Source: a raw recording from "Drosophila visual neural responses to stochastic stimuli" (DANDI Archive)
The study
The authors manipulate ion channel expression in single cell types of the fly's motion-detection circuit, and ask how the timing of excitatory and inhibitory inputs relates to the speed tuning of the direction-selective T4 (light edges) and T5 (dark edges) neurons.

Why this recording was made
It is one of many, from manipulated and control flies. By its label, this living female is a genetic control: it carries the RNAi transgene against the calcium channel cacophony, with no target cell type. T4 and T5 in the optic lobe express GCaMP6f, brighter when calcium rises. Left: fluorescence at fixed contrast. Right: dF/F against each pixel's 25th percentile in this clip, -36% (black) to +441% (white), dim pixels damped. The clip is the first 780 of 12762 raw frames, 4 averaged per frame: 195 frames, 0 to 59.69 s at the stated 13 Hz (a 3 Hz header is taken as an error). Averaging blurs fast events. Stored frames appear motion-corrected; one strongly shifted raw frame was moved back. Horizontal stripes or uniform flicker are probably stray stimulus light. The session included random gratings, but what was shown during this clip, and when, is not stored. Scale not recorded; the view may be rotated or mirrored.

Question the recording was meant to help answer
How do T4 and T5 respond to visual motion when no cell type is targeted for manipulation? Whether anything happens in this clip is not stated.

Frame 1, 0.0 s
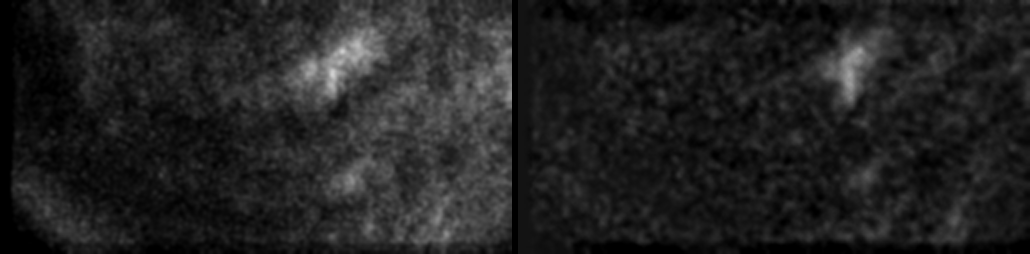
T4 and T5 are the fly's first direction-selective neurons. T4 dendrites in the medulla compare light-edge signals from neighbouring points in space, and T5 dendrites in the lobula do the same for dark edges. Other work shows that offset, differently timed excitatory and inhibitory inputs make each cell prefer one direction (PMC6338461), and that the axons sort into four lobula plate layers by direction (PMC5582866), retinotopically within each. Cacophony is the presynaptic calcium channel that triggers transmitter release (PMC9352347). Here its RNAi has no target cell type, so input timing should be normal and this fly gives a reference for speed tuning.

At the start, calcium is already raised in one compact, branched patch of neuropil, which stands well above its own lower-quartile level in dF/F, while most of the surrounding T4/T5 processes sit near theirs. A much weaker patch nearby and a faint streak at the far margin of the neuropil, on the side away from the curved tissue edge, may also be slightly active. Such local activity would fit a few neighbouring columns, probably axon terminals, seeing their preferred motion, but spontaneous activity is equally possible because stimulus timing is unknown. GCaMP6f decays over hundreds of milliseconds, so the triggering event may precede the clip. T4 and T5 cannot be separated here.

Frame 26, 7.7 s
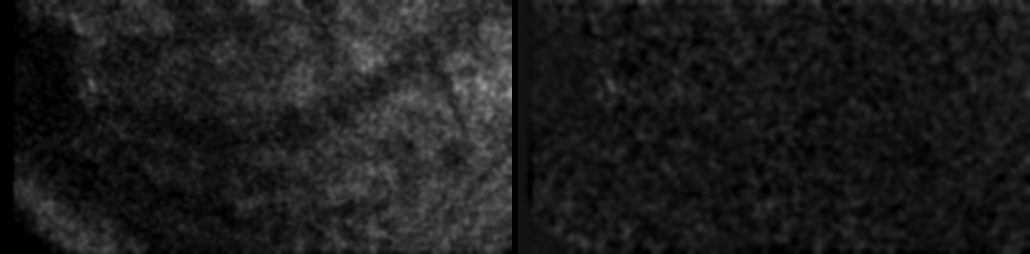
The T4/T5 processes that were active at the start return to rest within a second and stay there. The compact patch is still clearly raised at 0.3 s, nearly gone by 0.6 s and at rest by 0.9 s, and no comparable response appears at any moment up to 7.7 s. The streak at the far margin first brightens at 0.3 s and then fades over the next few seconds, and the weaker patch fades too, which makes it more likely that both were briefly active. This drop fits a short calcium transient ending: entry through voltage-gated channels stops, pumps and exchangers clear the calcium, and GCaMP6f releases what it bound. A small shift of the view after the first frame could have added to the loss.

The neuropil keeps its resting fluorescence, so the cells are still in view but quiet. Unbroken silence for about seven seconds in this many terminals suggests little spontaneous activity. Probably no effective motion reached these columns, though a blank screen, non-preferred motion or weak responses cannot be distinguished.

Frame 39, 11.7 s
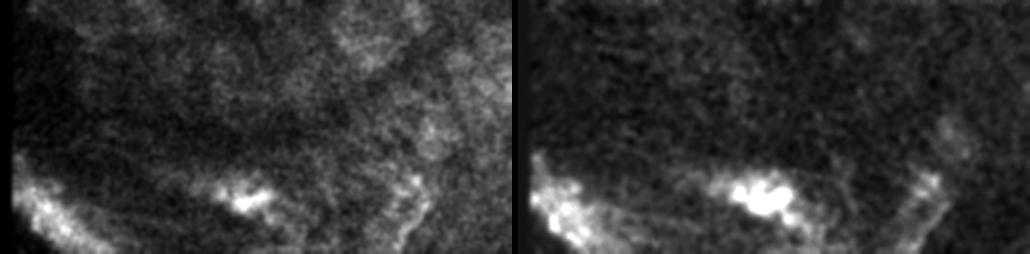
T4 and T5 become active again, first in fixed groups and then in a front that starts to travel. At 8.3 s the neuropil is still quiet. The tissue edge rises from 8.6 s, a band in the upper neuropil from 8.9 s, and a compact cluster across the darker gap by 9.2 s. By 9.8 s the band is a row of separate patches, and band and cluster stay active together until about 10.5 s, the cluster spreading slowly away from the tissue edge. A new spot appears at 10.8 s in the lower neuropil on the edge side, and becomes an oblique, branched process at 11.1 s. Through 11.4 and 11.7 s the strongest calcium moves step by step along this strip, away from the tissue edge, which itself flares strongly.

Progress in the same direction in each frame makes an edge passing successive columns of the retinotopic map the likeliest reading, and the staggered order argues against a general change in excitability. A faint diffuse light also rises across the whole field from 8.6 s, even where there is no labelled tissue. It is probably stray light from a brightening screen, so a light edge, and therefore T4, would fit, but the stimulus itself is not recorded. Thin paired strands by the fading cluster are probably neurites carrying calcium signals.

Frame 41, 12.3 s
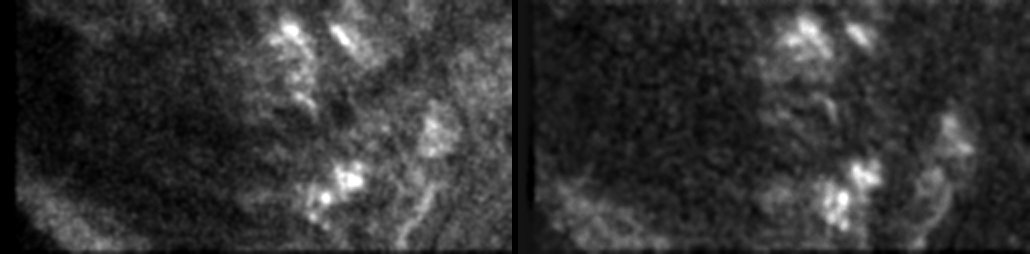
The active T4/T5 territory is now moving through the neuropil, with neighbouring groups of processes taking over from one another. The strong cluster of 11.7 s weakens by 12.0 s as the group next to it lights up, and by 12.3 s the first is nearly back to rest while calcium peaks in the second and in a patch beyond it. This handover, in three consecutive frames, strengthens the case for a travelling pattern: probably an edge crossing successive columns of the retinotopic map, each cell responding briefly before its calcium is cleared within GCaMP6f's decay time. Spread within one neuron would be far faster.

Across the darker gap, faint activity at 12.0 s becomes two bright patches and a thin curved process by 12.3 s, perhaps another layer or neuropil driven by the same motion. The tissue edge meanwhile decays. Opposite changes in different places argue against stray light or a change in excitability. A small depth shift could still contribute.

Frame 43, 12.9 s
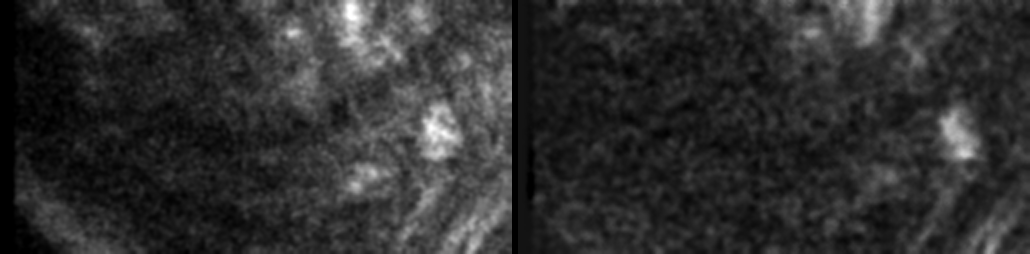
The travelling pattern continues on both sides of the darker gap, moving away from the tissue edge on each. In the lower neuropil, of the two T4/T5 patches that were bright at 12.3 s, the one farther from the edge falls less steeply: by 12.6 s its partner is almost at rest and it is clearly weaker, while the next cluster in line, only moderately active before, reaches its peak. By 12.9 s both patches are near baseline and that cluster has begun to decline. In the upper neuropil, the large cluster shrinks, then nearly returns to rest as an elongated process beyond it becomes strongly active.

From 11.1 to 12.6 s the lower front covers roughly 40% of the width of the field, close to a third of the width per second. Matching travel in two regions probably reflects one moving edge crossing two retinotopic maps or layers, rather than independent spontaneous events. Loss of most signal within about 0.3 s is fast but plausible for GCaMP6f. Parallel strands at the far margin, probably neurite bundles, also begin to brighten as the front nears that side, though a small movement of the tissue may contribute.

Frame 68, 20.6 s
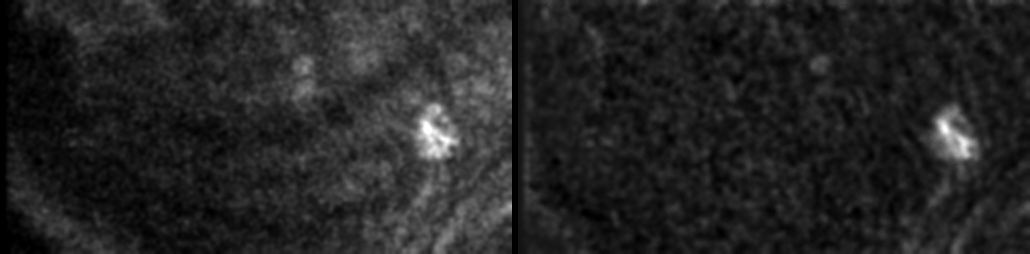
T4 and T5 fall largely silent after the sweep, then a few processes become active again, for longer this time. By 13.8 s the clusters on both sides of the darker gap are at or near rest, while the parallel strands at the far margin keep brightening, peak at 14.2 s and fade over about two seconds. The resting texture of the neuropil beside them matches other quiet moments from 13.8 s on, so this is more probably calcium in a neurite bundle than a depth shift, which is still not excluded.

A small paired patch in the upper neuropil rises from 15.7 s, is brightest near 16.9 s and wavers at a lower level through 20.6 s. The cluster active at 12.9 s begins to rise at 18.8 s, climbs over about a second and holds a plateau from 20.0 s, with a thin process, probably its neurite, faintly raised too. Its similar place and outline suggest that the same terminals are being driven again.

The cluster does not return to rest between 18.8 and 20.6 s, which points to slow, sustained or closely repeated input rather than one brief event. No front travels now, and the diffuse light stays raised and steady, so probably no edge is crossing these columns. Spontaneous or fly-specific activity is a real possibility.

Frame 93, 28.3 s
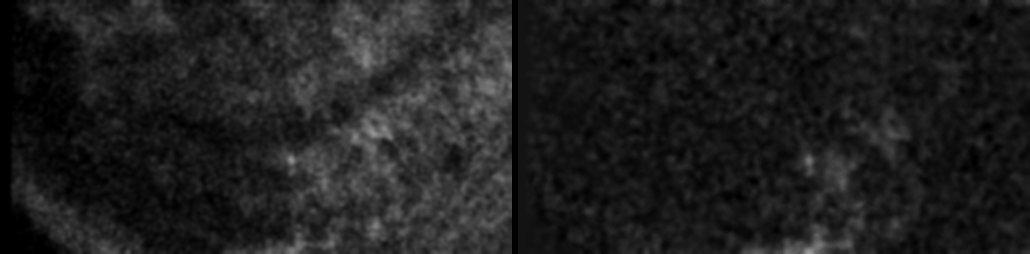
T4 and T5 first lose the sustained cluster, then produce a second travelling front through the lower neuropil. The cluster declines from 21.5 s and is at rest by 23.1 s, ending several seconds of raised calcium, probably as its input stopped. At 23.1 s a thin, beaded chain lights up at the curved end of the lower neuropil on the tissue-edge side. In each following frame the peak lies farther along the strip, and by 24.6 to 24.9 s it has crossed almost half of the field, away from the tissue edge. Groups in the upper neuropil join from 24.6 s. This front follows nearly the same strip as the one at 11 s, in the same direction and at a similar rate, so an edge again probably drove successive columns.

The diffuse light falls while the front passes, where at 8.6 to 13 s it rose. A dark edge, and so T5, would fit, but this remains a guess. No fixed band and cluster precede it this time, and a mesh of processes with a few hot spots lingers beyond the gap to 25.8 s. Faint patches and a streak at that neuropil's margin persist through 28.3 s, so calcium there is cleared slowly or driven again. The parallel strands at the far margin stay bright from about 21.8 to 24.9 s and are probably neurites of other cells, although movement could contribute.

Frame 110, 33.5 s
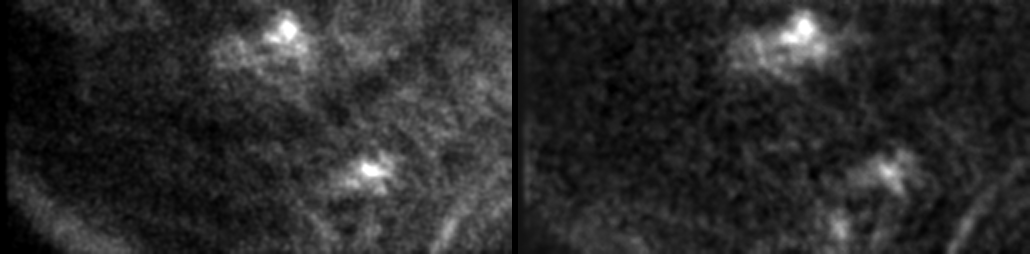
T4 and T5 go quiet for a few seconds, then fire strongly again on both sides of the darker gap. The leftover activity of 28.3 s is almost gone by 29.2 s, and from 30.2 to 32.3 s the neuropil stays near rest, with only specks close to noise. At 32.6 s curved parallel strands brighten at the far margin, while the later clusters are still silent. At 33.2 s groups in the upper neuropil and across the gap rise within the same frame, and by 33.5 s a large upper cluster has a very bright core within a weaker mesh of processes, with a compact cluster and a smaller patch active across the gap.

Joint onset within about 0.3 s after a quiet spell fits shared visual input to two layers or maps better than coincident spontaneous activity. The upper groups and the compact cluster lie close to those that opened the activity at 9 s, and the diffuse light is rising again, so a similar stimulus is probably being shown. The core and mesh probably reflect strongly and weakly driven neighbouring terminals. The strands' earlier appearance is probably calcium in a neurite bundle, since the resting texture beside them is unchanged, though tissue movement is not excluded.

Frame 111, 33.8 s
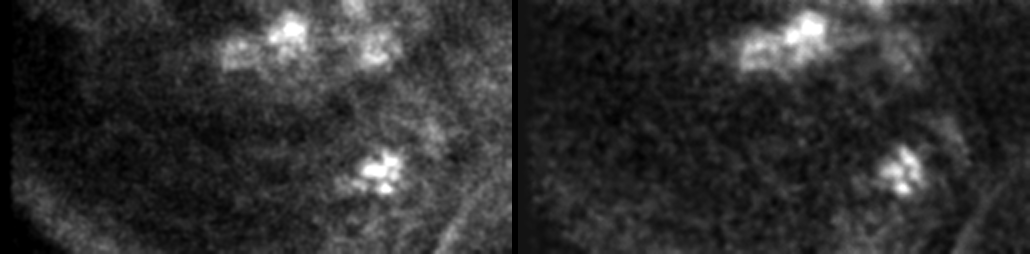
T4 and T5 activity spreads to more processes within one frame, as the groups already firing at 33.5 s stay active. In the upper neuropil, the very bright core stays strong while the weaker mesh beside it rises towards it. On the core's other side, a quiet patch brightens along with a spot at the upper limit of the view. Its dF/F rise is modest because resting fluorescence there is already higher. Across the darker gap, the compact cluster strengthens and resolves into several bright puncta, probably boutons or neighbouring terminals, while the smaller patch near it fades.

Recruitment on both sides of the core is not a one-way handover like that near 12 s. It fits motion reaching several neighbouring columns at once, or a patterned stimulus such as a grating, but stimulus timing is unknown. The margin strands weaken as these clusters stay strong, which favours a focus change or separate neurites. A small shift in view could also alter cluster outlines, but is unlikely to explain the whole new patch.

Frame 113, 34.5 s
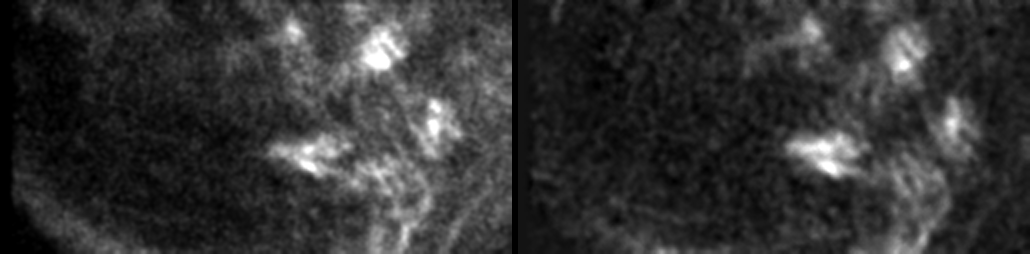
T4 and T5 activity now hands over to neighbouring processes on both sides of the darker gap. In the upper neuropil, the core and its adjoining mesh drop sharply by 34.2 s as the patch on the core's other side peaks, and by 34.5 s only a weak spot and thread remain while that patch stays strong. So the two-sided recruitment at 33.8 s now looks more like the start of a one-way handover, away from the tissue edge.

Across the gap, the punctate cluster holds through 34.2 s, then gives way to a branched group nearer the tissue edge, which rises from barely active to intense in one frame. A separate patch on the cluster's other side, farther from the edge and faint at 33.8 s, has meanwhile grown into a strong one.

Activity thus leaves this cluster's territory on both sides. The slower spread away from the edge, seen in the upper neuropil and in the far patch, and the abrupt start close to the gap on the edge side probably have different causes: a response that began at 33.2 s and is ending, and a new front setting out. Layers tuned to different directions would allow both. Curved strands by the fading cluster, perhaps neurites, also brighten, but movement of the tissue could contribute.

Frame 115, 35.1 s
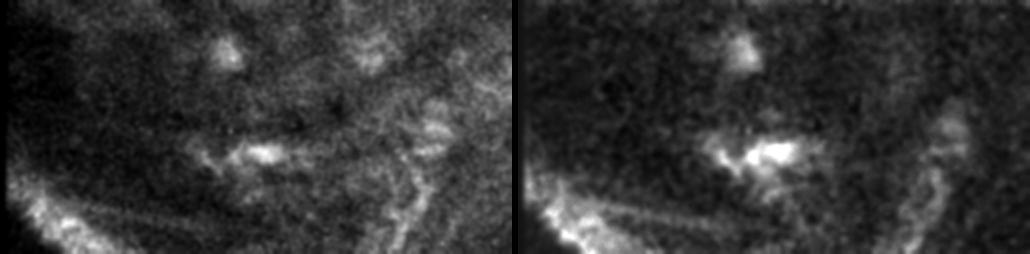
T4 and T5 activity now advances through the lower neuropil toward the tissue edge. The branched group that was intense at 34.5 s gains an even stronger core closer to the edge by 34.8 s, while its far end dims. By 35.1 s the core has narrowed and a V-shaped process ahead of it has joined in, so successive columns are probably being driven as an edge sweeps across the map. The direction is opposite to the sweeps at 11 and 23 s, and this one runs along a strip closer to the darker gap. That fits a different lobula plate layer, tuned to the opposite direction, taking the response. The view shifts slightly the same way at 35.1 s, but by much less than the activity or the offset between strips.

In the upper neuropil, the formerly strong patch fades to near rest in dF/F as a patch nearer the tissue edge lights up, in territory that was active at 33.8 s. The shift is in the same direction as below, so both regions probably follow one edge. The smaller patch and curved strands weaken.

The tissue edge and thin processes beside it brighten strongly from 34.8 s, as they did at 11.4 to 11.7 s. This is probably calcium in another T4/T5 territory, though depth or lateral movement could contribute.

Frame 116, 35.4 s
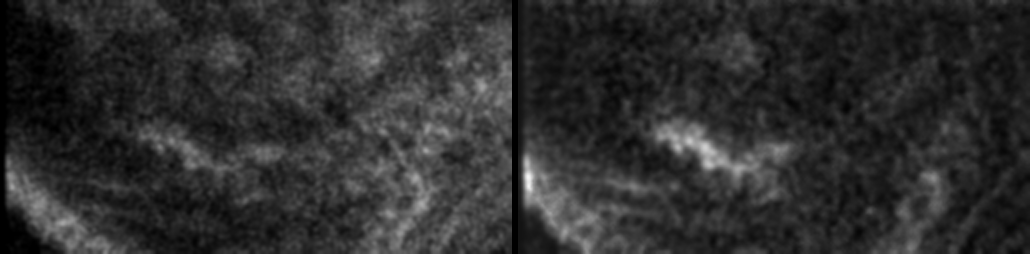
T4 and T5 activity keeps advancing through the lower neuropil toward the tissue edge, now in its third consecutive step. The very bright core of 35.1 s loses most of its signal, while the V-shaped process ahead of it stays active and continues into an oblique chain of bright puncta that was nearly silent before. The bend of the V stays almost in place, so new processes have been recruited rather than the same ones carried along. The puncta are probably boutons or terminals of neighbouring columns, driven in turn as an edge passes, while calcium is cleared from those behind. This front is weaker than the core was, perhaps because fewer cells respond or motion suits them less.

The upper patch falls almost to rest within one frame, and the patch and curved strands on the far side weaken. The tissue-edge processes fade too, much as they did at 12.0 to 12.3 s after their earlier flare, which fits calcium being cleared there; a change in outline leaves room for some tissue movement.

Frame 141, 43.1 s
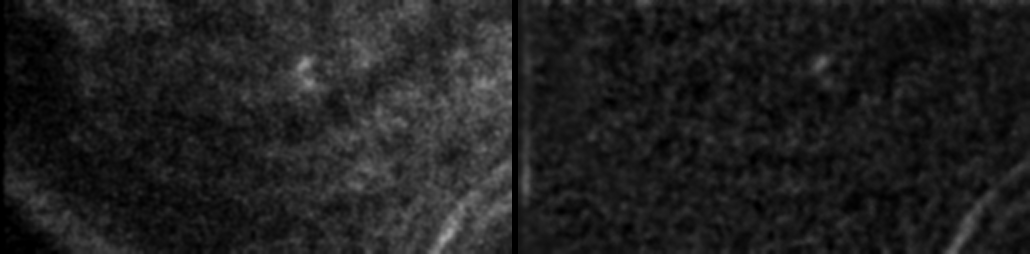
T4 and T5 finish the sweep and then fall almost silent, until one small spot in the upper neuropil becomes briefly active. The front goes farther toward the tissue edge at 35.7 s, weakening as it nears the curved end of the neuropil, and leaves only a trace there at 36.0 s. By 36.6 s front and tissue-edge activity are nearly gone, and the neuropil stays near rest to 41.8 s. From 34.5 to 35.7 s the front crossed roughly 40% of the field, about a third of the width per second, close to the rate of the earlier sweeps in the other direction. As in earlier quiet spells, these cells show little sustained activity without effective input. The diffuse light remains raised throughout, so a brighter screen by itself does not keep them active.

A paired spot rises from about 42.2 s, peaks at 42.8 s and is already fading at 43.1 s. It lies where the pair of 16 to 21 s was, so the same one or two terminals are probably active again, with weak input or spontaneously.

Curved strands at the far margin are faint at 39.4 s and clear from 41.8 s. The resting texture beside them does not change, so calcium in a neurite bundle is somewhat likelier than a slow depth shift.

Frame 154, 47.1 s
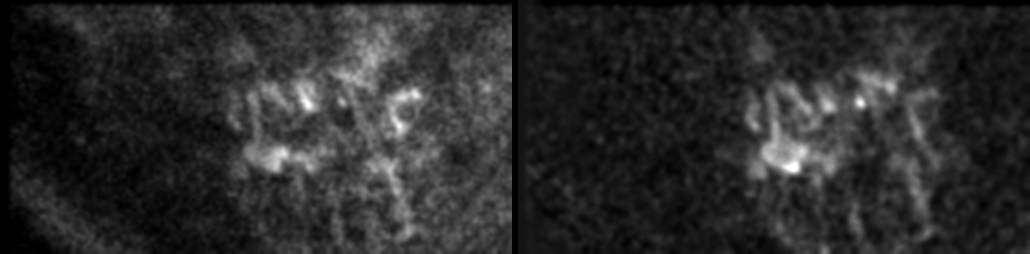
T4 and T5 stay silent for about two seconds, then become active across the most extensive network of processes seen for some time. The paired spot of 43.1 s is almost gone by 43.7 s, so it was a small, brief event, and the neuropil is at rest through 45.8 s. At 46.2 s one patch in the upper neuropil lights up alone. By 46.5 s patchy clusters are active on both sides of the darker gap, so the upper neuropil leads by about 0.3 s. By 47.1 s activity has moved along the lower strip toward the tissue edge, where a very bright compact patch stands with a thin process rising from it and a beaded row, while long oblique processes light up on the other side.

Near-joint onset after silence again fits shared visual motion. The front moves in the same direction as at 34.5 s and along the same strip close to the gap, so the same direction-tuned layer is probably driven. The diffuse light is falling, as at 23 s, so a dark edge and T5 would fit, but this is a guess. The long thin processes do not travel and are probably neurites joining active terminals, so calcium is not confined to boutons.

The view shifts at 46.5 s, so altered depth may shape which processes appear, but hardly the intense patch. The margin strands vanish by 44.9 s with the neuropil quiet.

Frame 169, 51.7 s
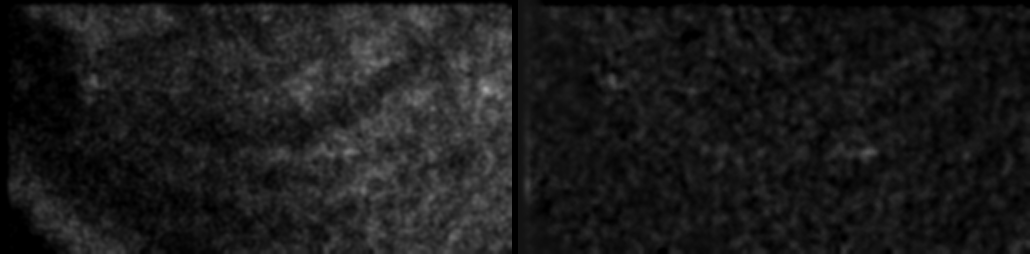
T4 and T5 activity sweeps on to the far curved end of the neuropil, then dies away into another quiet spell. The very bright patch of 47.1 s spreads toward the tissue-edge side by 47.4 s, becomes an elongated group farther along by 47.7 s, and by 48.0 s a strong cluster stands at the curved end, while the patch, its thin process and the beaded row are almost back to rest. The path is thus continuous. From 46.5 to 48.0 s the front covers almost half the field, at about a third of its width per second, which fits a single edge crossing successive columns at a steady pace. The thin process falling with its patch fits its being a neurite of those cells.

The end cluster is much weaker by 48.3 s, leaving a beaded arc that lingers to about 49.5 s and is nearly gone by 50.2 s. The long oblique processes fade more gradually, into 48.9 s, so their input probably lasted longer or calcium clears more slowly there. The diffuse light has fallen by about 50 s, as after the sweep at 23 s. At 51.1 s a small spot near the arc's end and a weak strip along the neuropil margin rise briefly. Weak input, spontaneous activity or a small shift could explain them. By 51.7 s only faint specks remain.

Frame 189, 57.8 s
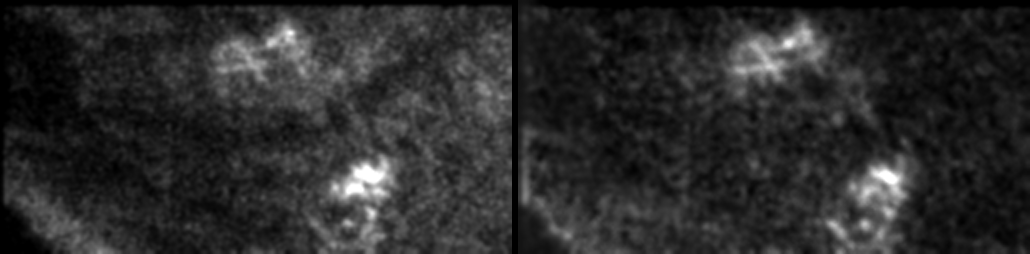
T4 and T5 stay quiet for about five seconds, then become strongly active on both sides of the darker gap. The leftover specks are gone by 53.8 s. A thin process in the upper neuropil is weakly raised from 54.5 s and nearly gone by 55.7 s, so it is probably weak input or a spontaneous event. At 56.9 s the later clusters are still silent, apart from a diffuse trace near the lower one that barely exceeds noise. The compact lower cluster lights up at 57.2 s, and the upper groups follow clearly at 57.5 s.

By 57.8 s the lower cluster has a very bright core with puncta around it, probably neighbouring terminals driven unequally, and crossing processes are active in the upper neuropil. These groups lie where activity opened at 9 to 10 s, and the overall pattern is much the same, with the tissue edge rising alongside as it did then. Repeated use of the same terminals after silence strongly favours a repeated visual stimulus over chance spontaneous events. The diffuse light starts to rise with them, as at 8.6 and 33 s, which again suggests a brightening screen. A faint oblique strand between the clusters may be a neurite. The view shifts at this moment, so movement could explain that strand, but hardly the two intense clusters.

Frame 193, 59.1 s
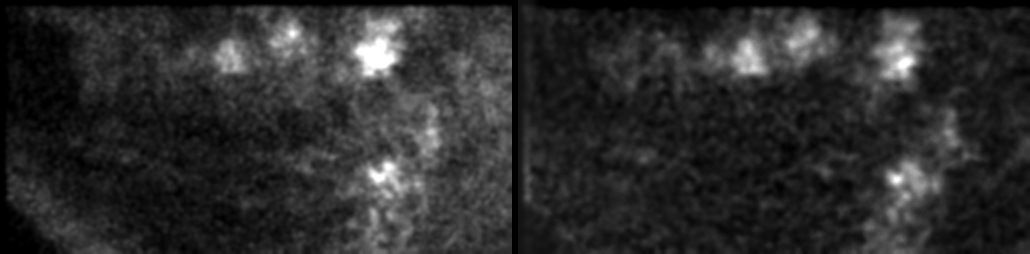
T4 and T5 now add new active groups while the earlier ones keep firing, so activity expands rather than handing over as cleanly as near 12 s. In the upper neuropil, a weak row of processes toward the tissue edge joins by 58.2 s and is fading by 58.8 s. On the opposite side, a patch that is faint at 58.5 s strengthens in each frame and becomes intense by 59.1 s. GCaMP6f can rise faster than this, so the ramp probably reflects growing drive or more terminals joining.

The two original upper patches remain active, though smaller. The lower cluster stays strong through 58.8 s, then weakens as a process farther from the tissue edge brightens. Late recruitment away from that edge in both territories fits shared motion reaching neighbouring columns, while the persistence suggests prolonged or repeated input, perhaps several edges. A shift after 57.8 s probably altered the crossing outlines, but hardly explains the later ramp.

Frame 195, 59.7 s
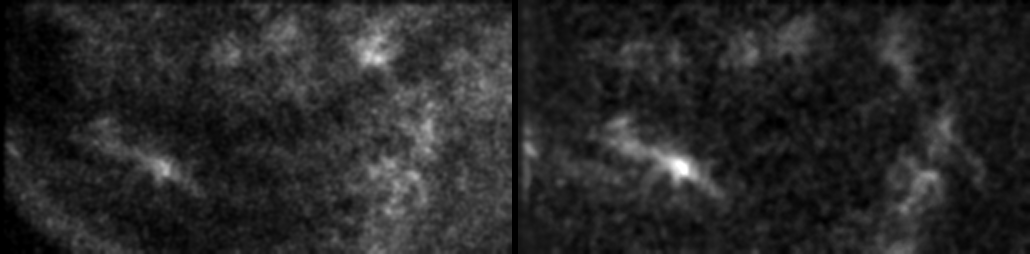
T4 and T5 activity now leaves the groups that had been firing together and starts again in the lower neuropil on the tissue-edge side. The intense upper patch drops by 59.4 s, soon after its ramp, while the two original patches mostly hold and then fade by 59.7 s. The lower cluster weakens to a curved remnant, and the process beside it stays moderately active. Their drive has probably ended or moved on, and calcium is being cleared.

The new process is barely above noise at 59.1 s and moderately active by 59.4 s. By 59.7 s it is a long oblique strand with a very bright core farther from the tissue edge. It has the place, outline and order of the spot and oblique process of 10.8 to 11.1 s, with which the sweep away from the tissue edge began, and it follows the same opening groups. So these are probably the same columns, driven by the leading part of another edge in the same direction, although the clip ends before any further travel. Its place far from the gap matches the strip used by the other sweeps in that direction. The view shifts at 59.7 s, so movement may add to the strand's length, the tissue-edge spot and the general dimming, but the rise began before it.

